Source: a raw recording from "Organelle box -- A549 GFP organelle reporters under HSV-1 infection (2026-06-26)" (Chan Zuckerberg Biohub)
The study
Live A549 human lung adenocarcinoma cells, each well carrying one GFP-tagged organelle marker, are left uninfected or given mCherry-tagged herpes simplex virus 1 (HSV-1) at MOI 3 and imaged on a spinning-disk confocal. The collection covers several markers; this one was filmed in 9 uninfected fields (well A2) and 32 infected fields (wells B2, C2).

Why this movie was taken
It is one infected field, well B2, from a systematic set, not chosen for what it shows; it may be uneventful. Top left: GFP-tagged H2BC21, a chromatin marker (maximum projection, which may not span the cells' whole depth). Top right: label-free phase, one plane. Bottom left: the virus's mCherry, which reports infected cells by filling them, one plane. Bottom right: Hoechst (DNA), one plane. There are 7 frames, at 0, 3, 6, 9, 12, 15 and 18 h after virus was added; 0.352 µm per pixel. Cells can move, divide or detach unseen between frames. Fluorescence is reduced in size, with gamma 0.7 and fixed contrast; the brightest parts can saturate. Bleaching, drift and focus are not corrected. Fields of one well may overlap and are not independent replicates.

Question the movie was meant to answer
Do chromatin, DNA stain, cell shape and viral mCherry signal change over 18 h after HSV-1 is added, and if so when and in which cells?

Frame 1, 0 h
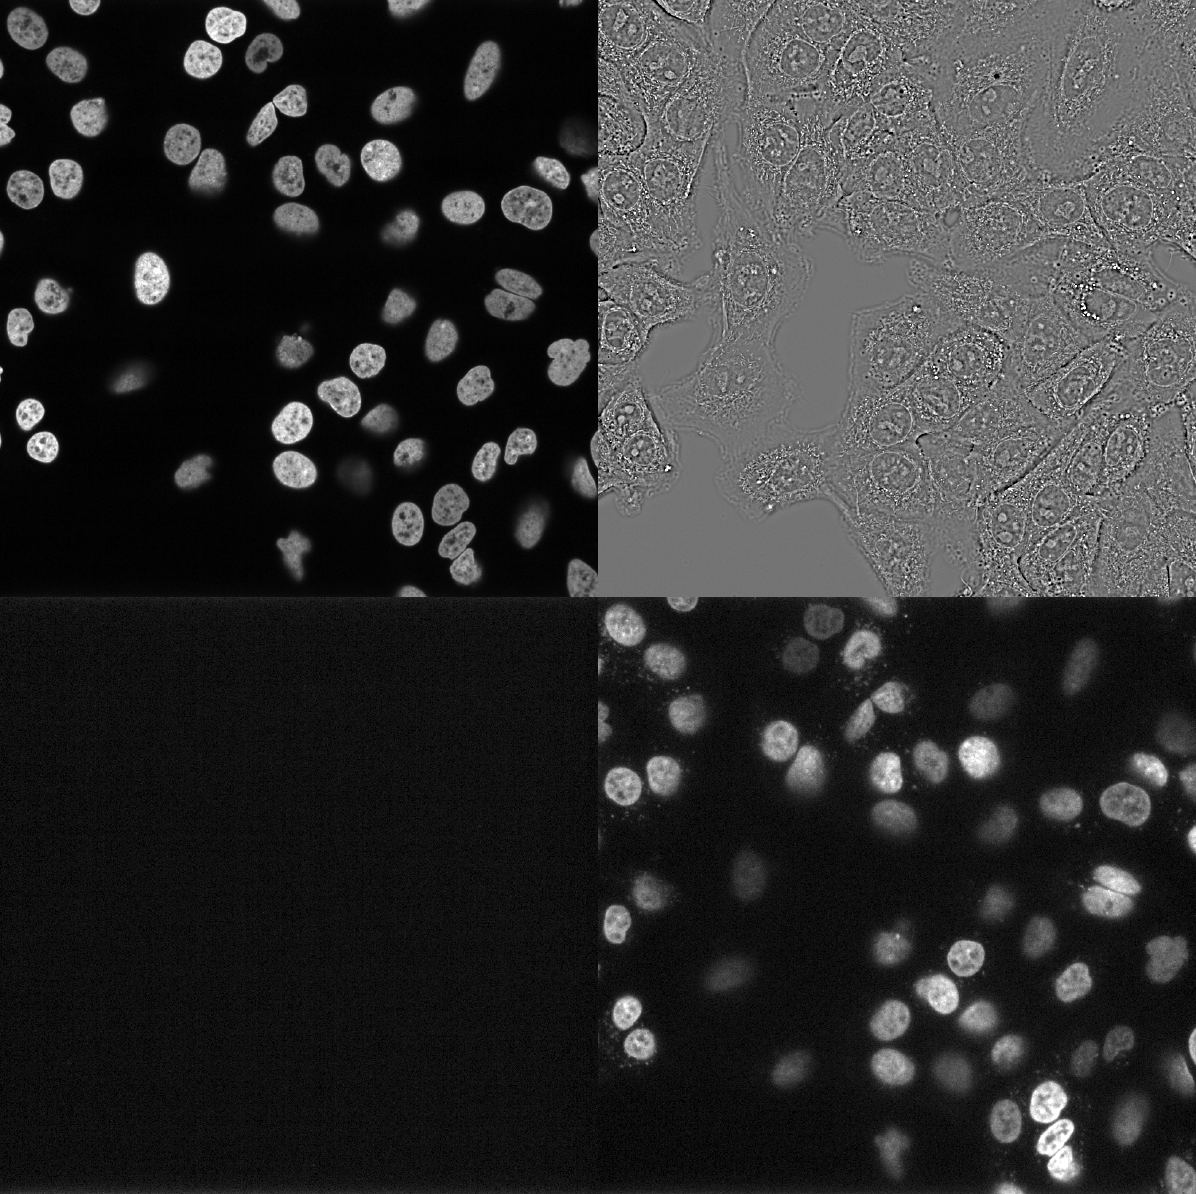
These A549 cells are an adherent, lung-derived epithelial line still in their uninfected-looking state: flat and spread in a patchy sheet, with thin lamellae reaching into cell-free gaps and granular cytoplasm around each nucleus. H2B-GFP is built into nucleosomes, so it maps chromatin. Both it and Hoechst, which binds DNA directly, show smooth oval or lobed interphase nuclei with mottled chromatin and dark holes that match the nucleoli seen in phase. I see no clear mitotic figure, though several close nuclear pairs are probably recent sisters. H2B-GFP and Hoechst do not rank nuclei alike; uneven reporter expression, dye uptake and a projection compared against a single plane could all contribute.

From other work, HSV-1 fuses with the cell, its capsid travels to a nuclear pore and releases DNA into the nucleus, and viral genes are then expressed in waves. Replication compartments grow there and push host chromatin toward the nuclear edge, and cells often round up later. The experiment asks whether and when that happens here, cell by cell.

mCherry is at background throughout, as expected before viral genes have been expressed. That does not show which cells have taken up virus: at MOI 3, random delivery would leave about 5% without an infectious particle.

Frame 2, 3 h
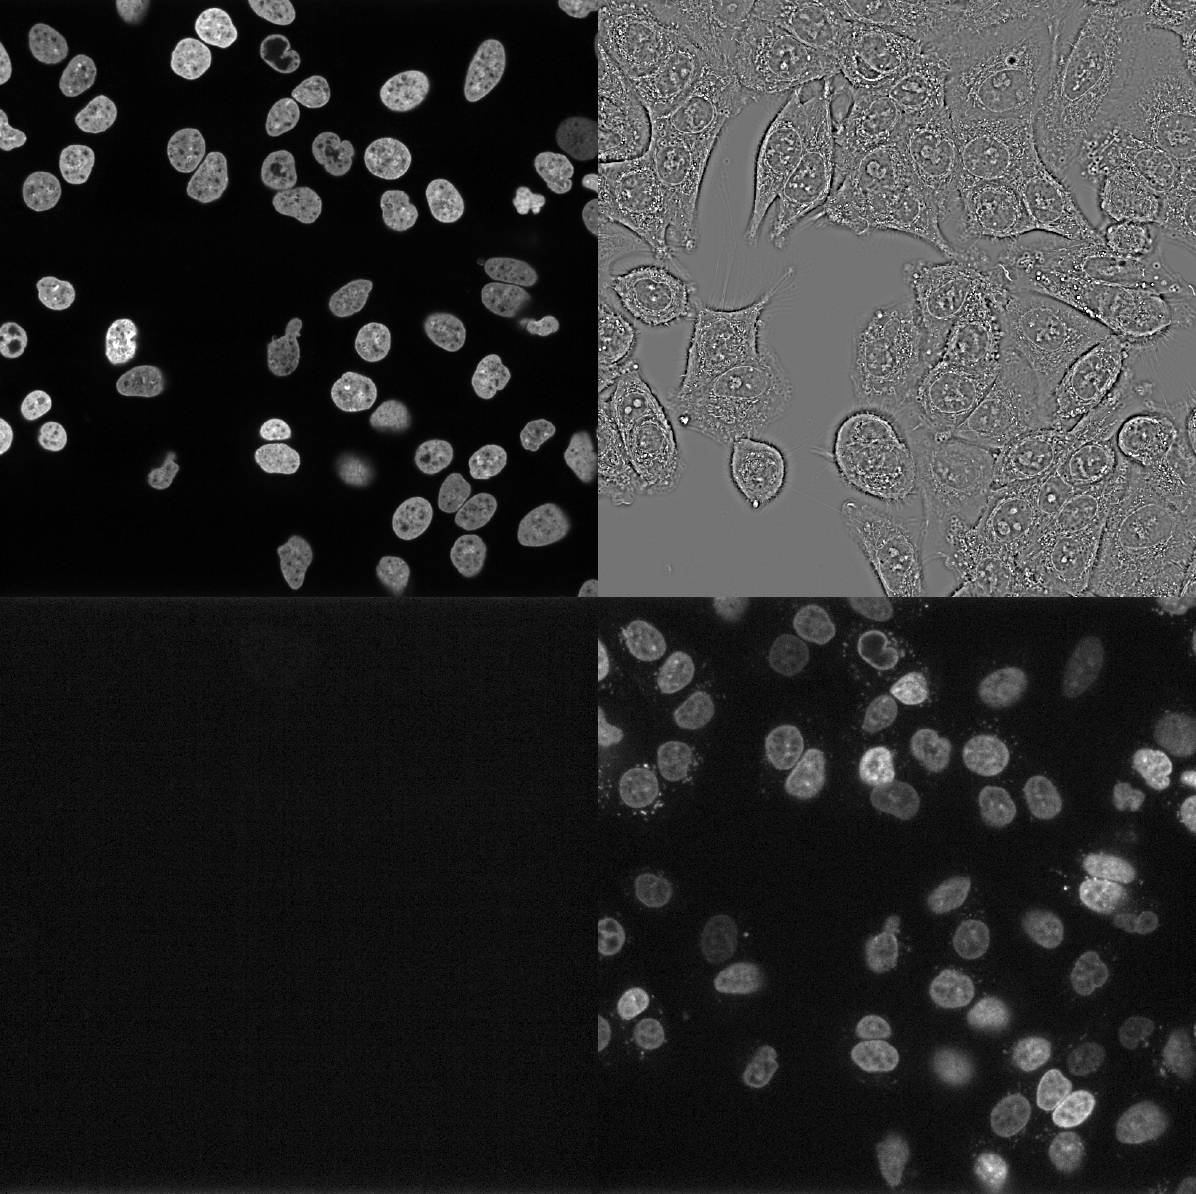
By 3 h many cells have pulled in their edges, and two nuclei have begun to lose chromatin from their interiors. Broad lamellae have shrunk, gaps have opened in the sheet, and several cells are compact and thick-edged, some with retraction fibres still holding the substrate. Two uninfected fields from the same experiment stay flat and spread over these three hours, so the contraction is probably an early effect of virus or inoculum on actin and adhesion, although different handling of the wells is not excluded.

Near the top of the field, a kidney-shaped nucleus that had filled chromatin now confines H2B-GFP and Hoechst to a rim around a large void. Both markers agree, so host chromatin has probably been displaced, as an expanding viral replication compartment would do, although 3 h is early. A barely detectable mCherry haze over the same cell supports infection there. At the left edge a second nucleus, which had only small nucleolar holes, now has two large voids in both markers but no convincing mCherry, probably an earlier stage of the same change. Smaller holes in other nuclei could be nucleoli.

Most nuclei remain mottled; their crisper texture may be focus. A few are small, lobed or tailed, perhaps from contraction or cell stress.

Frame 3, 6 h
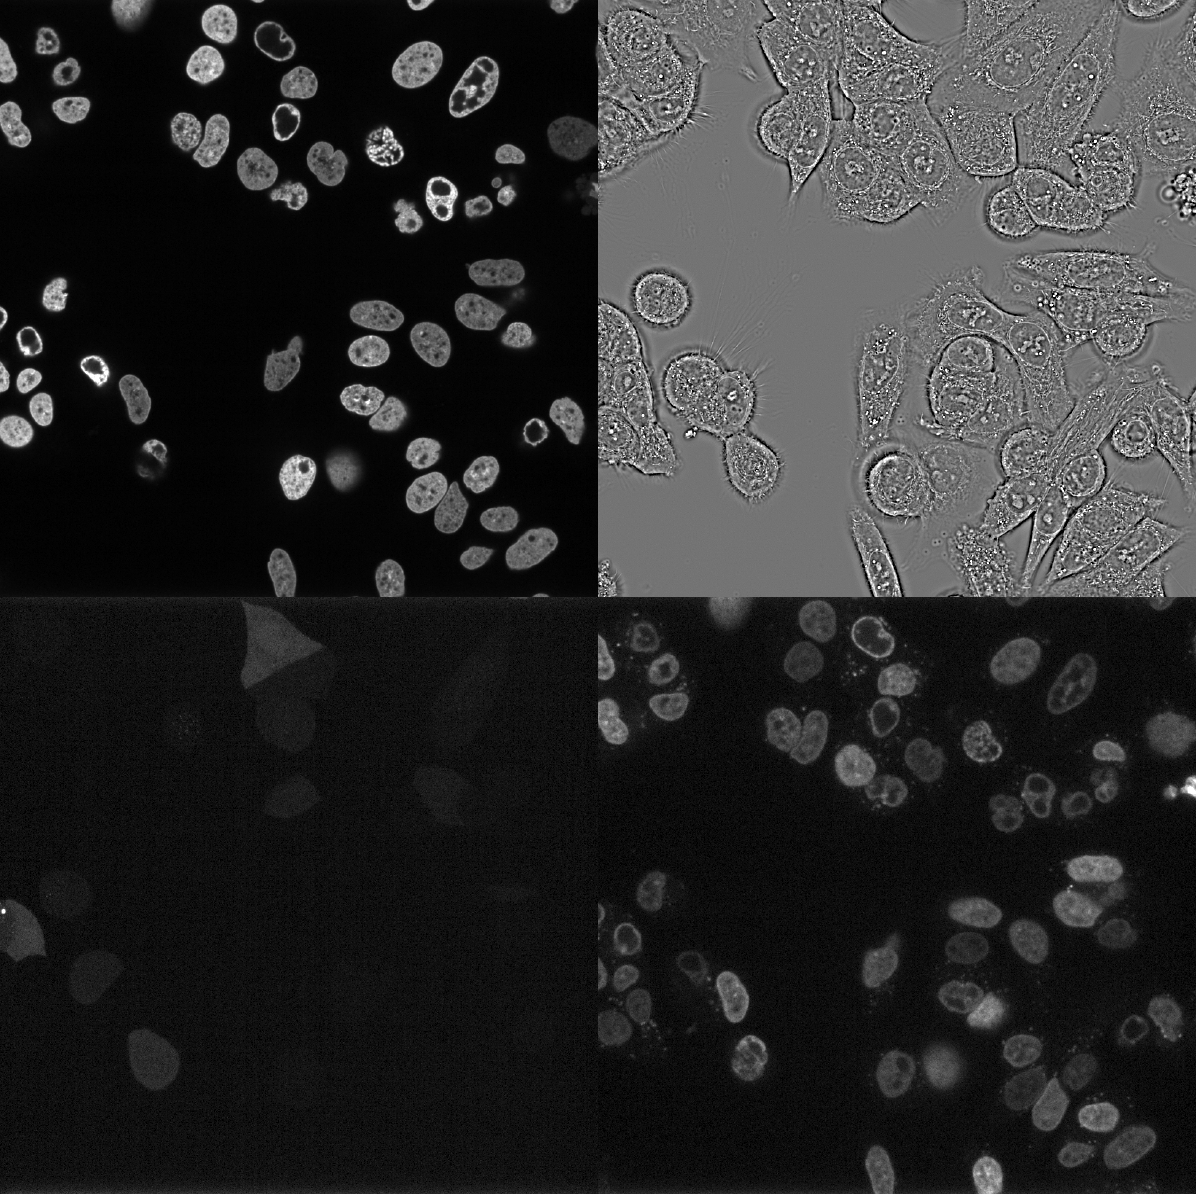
Infection is now established in about ten cells, out of step with one another, with a fainter haze in several more. The cell whose chromatin was already marginalised at 3 h is now among the brightest for mCherry, supporting the earlier reading. Its nucleus remains a thin rim of H2B-GFP and Hoechst around a large void. Most newly mCherry-positive cells have altered nuclei too: the long nucleus near the top right, mottled at 3 h, now holds several voids, and others have one or two voids or a rim. This fits viral replication compartments growing, perhaps merging, and displacing host chromatin.

A few coarsely clumped or voided nuclei still have mCherry at background, so chromatin change can precede detectable reporter. Most lower-right nuclei remain mottled and mCherry-negative, which may mean slower infection or none.

The sheet has split further, and several cells have rounded, one tethered by radiating retraction fibres. Some of these are mCherry-positive and others are not. Uninfected fields remain spread at this time, so the contraction of mCherry-dark cells is probably an effect of infection before the reporter shows, or of the inoculum, rather than of culture alone. At the right edge, a blebbed cell with intensely Hoechst-bright, clumped DNA is probably dying.

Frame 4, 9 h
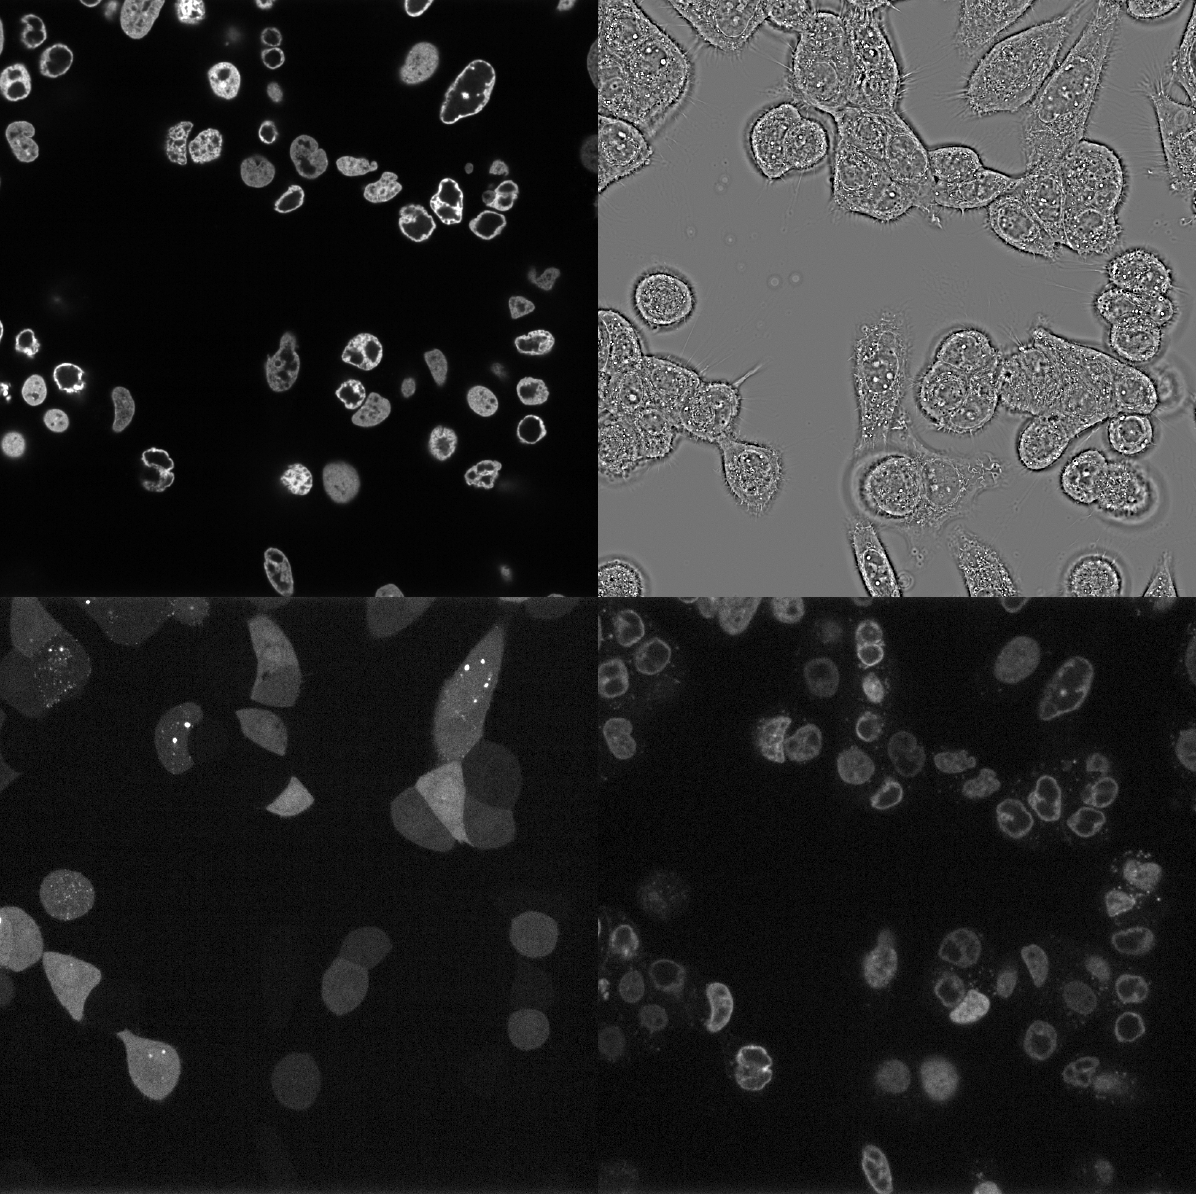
Infection has become visible in more than half of the cells over these three hours, rising from about ten clearly positive to more than thirty, with host chromatin collapsing outward in most of them. The long nucleus near the top right shows the sequence best: its several voids at 6 h have become one large void inside a thin H2B-GFP and Hoechst rim, leaving a small chromatin island at its centre. Merging replication compartments would produce this; in Vero cells, ICP4-labelled compartments coalesce as chromatin moves to the nuclear edge [PMC6832731]. The cell is now clearly mCherry-positive.

Near the right edge, a small nucleus already fully rimmed at 6 h, when its mCherry was barely above background, now sits in a bright cell, so chromatin displacement was well advanced while the reporter was still minimal. Many lower-right nuclei are now coarsely voided or rimmed where that group had been mottled, so at least some were slow rather than uninfected. One of these, in a rounded cell, is voided with mCherry still at background. A flat cell in the lower centre still has smooth chromatin and no mCherry.

Bright mCherry puncta overlie a few nuclei; viral assemblies or reporter aggregates are both possible. The lower-right cells have contracted into rounded clusters, probably as viral disruption of adhesion and cytoskeleton adds to earlier stress.

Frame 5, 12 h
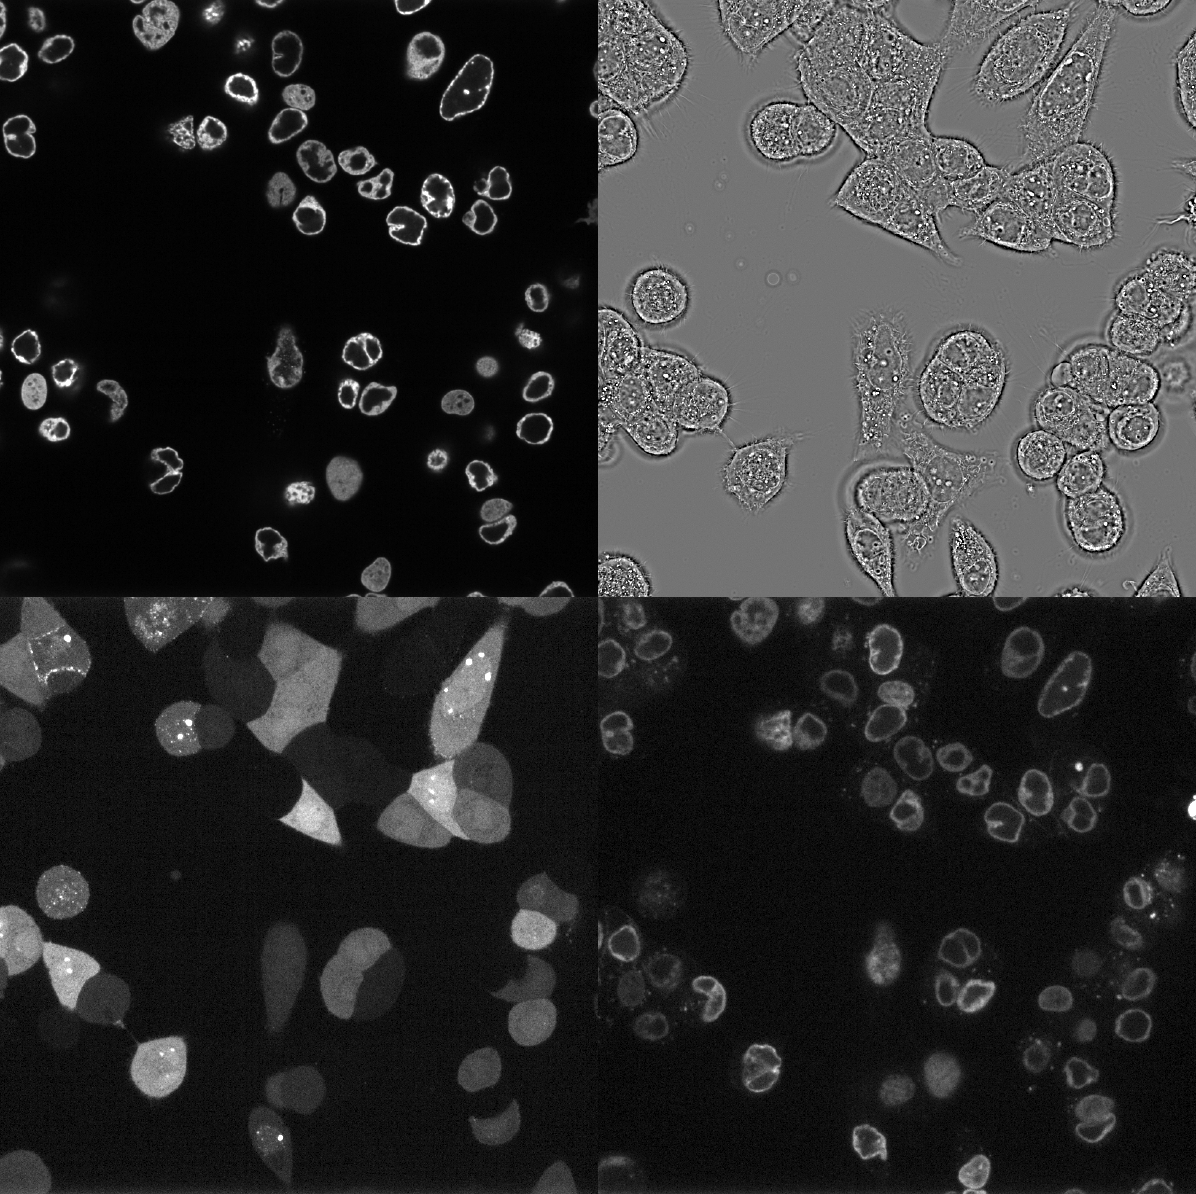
Infection has moved into a high-expression phase in many cells while slower cells catch up, so that roughly four in five nuclei now lie in clearly mCherry-positive cells. Cells already positive at 9 h are mostly brighter, and dim signal has appeared in neighbours. Chromatin change again runs ahead of strong reporter: a nucleus at the bottom edge, voided with only a faint haze at 9 h, is now a rim in a positive cell, and the mottled nucleus beside the long one has developed a large void with barely any mCherry yet. The long nucleus keeps its rim, so its displacement looks complete, though its largest mCherry puncta have grown.

In an elongated cell left of the central cluster, mCherry has risen, nuclear voids have widened, and faint H2B-GFP specks now lie outside the nucleus. Chromatin-containing fragments or leakage are possible.

In an upper-left cell, scattered puncta now line its borders with neighbours, nearly continuously along the lower one. In other epithelia HSV-1 gE and gI direct virions to junctions for cell-to-cell spread [PMC8704881], so these are possibly viral material. Adjacent cells still differ sharply in mCherry, arguing against widespread fusion.

Right-side clusters have rounded further, but the top-centre cells remain spread. The flat lower-centre cell still has smooth chromatin and no mCherry.

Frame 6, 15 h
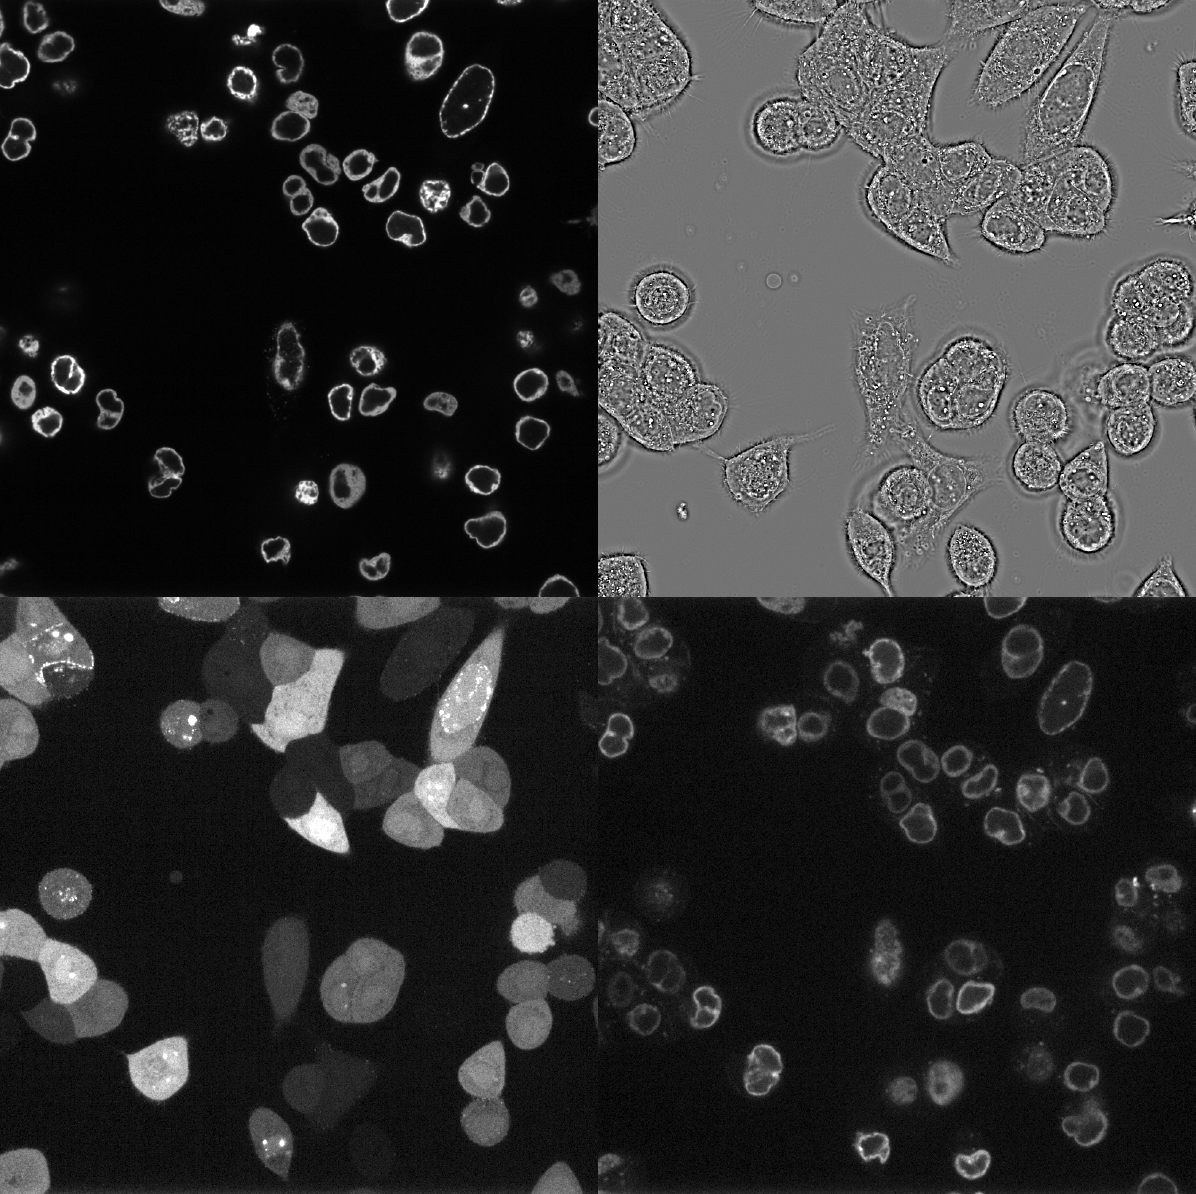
The infection has now reached several of the slowest cells, though a mottled lower-right nucleus is still mCherry-dark. The flat lower-centre cell, smooth and mCherry-negative through 12 h, now has a voided nucleus and a faint mCherry haze, so it was late rather than resistant. It could have been infected late by neighbours or have expressed slowly from the first inoculum. A smooth nucleus at the bottom edge has likewise become voided and rimmed with barely any mCherry, while the voided cell beside the long one is now dimly positive.

The long nucleus has spread from about 325 to 385 µm² since 12 h, consistent with the nuclear enlargement that follows chromatin marginalisation in other HSV-1-infected cells [PMC6832731]. Its few large mCherry puncta have given way to about twenty of mixed size, over half within 2 µm of the nuclear edge, possibly viral assemblies gathering near the envelope; reporter aggregates remain possible. The upper-left junctional line has brightened and thickened, and a second large spot has appeared over that cell's nucleus.

In the central cluster, mCherry has evened out across cells because the dark one has caught up. Faint borders persist, favouring catch-up expression, though local fusion is not excluded. One right-hand rimmed nucleus now appears as coarse clumps, perhaps late-stage collapse, or an optical section grazing its chromatin shell.

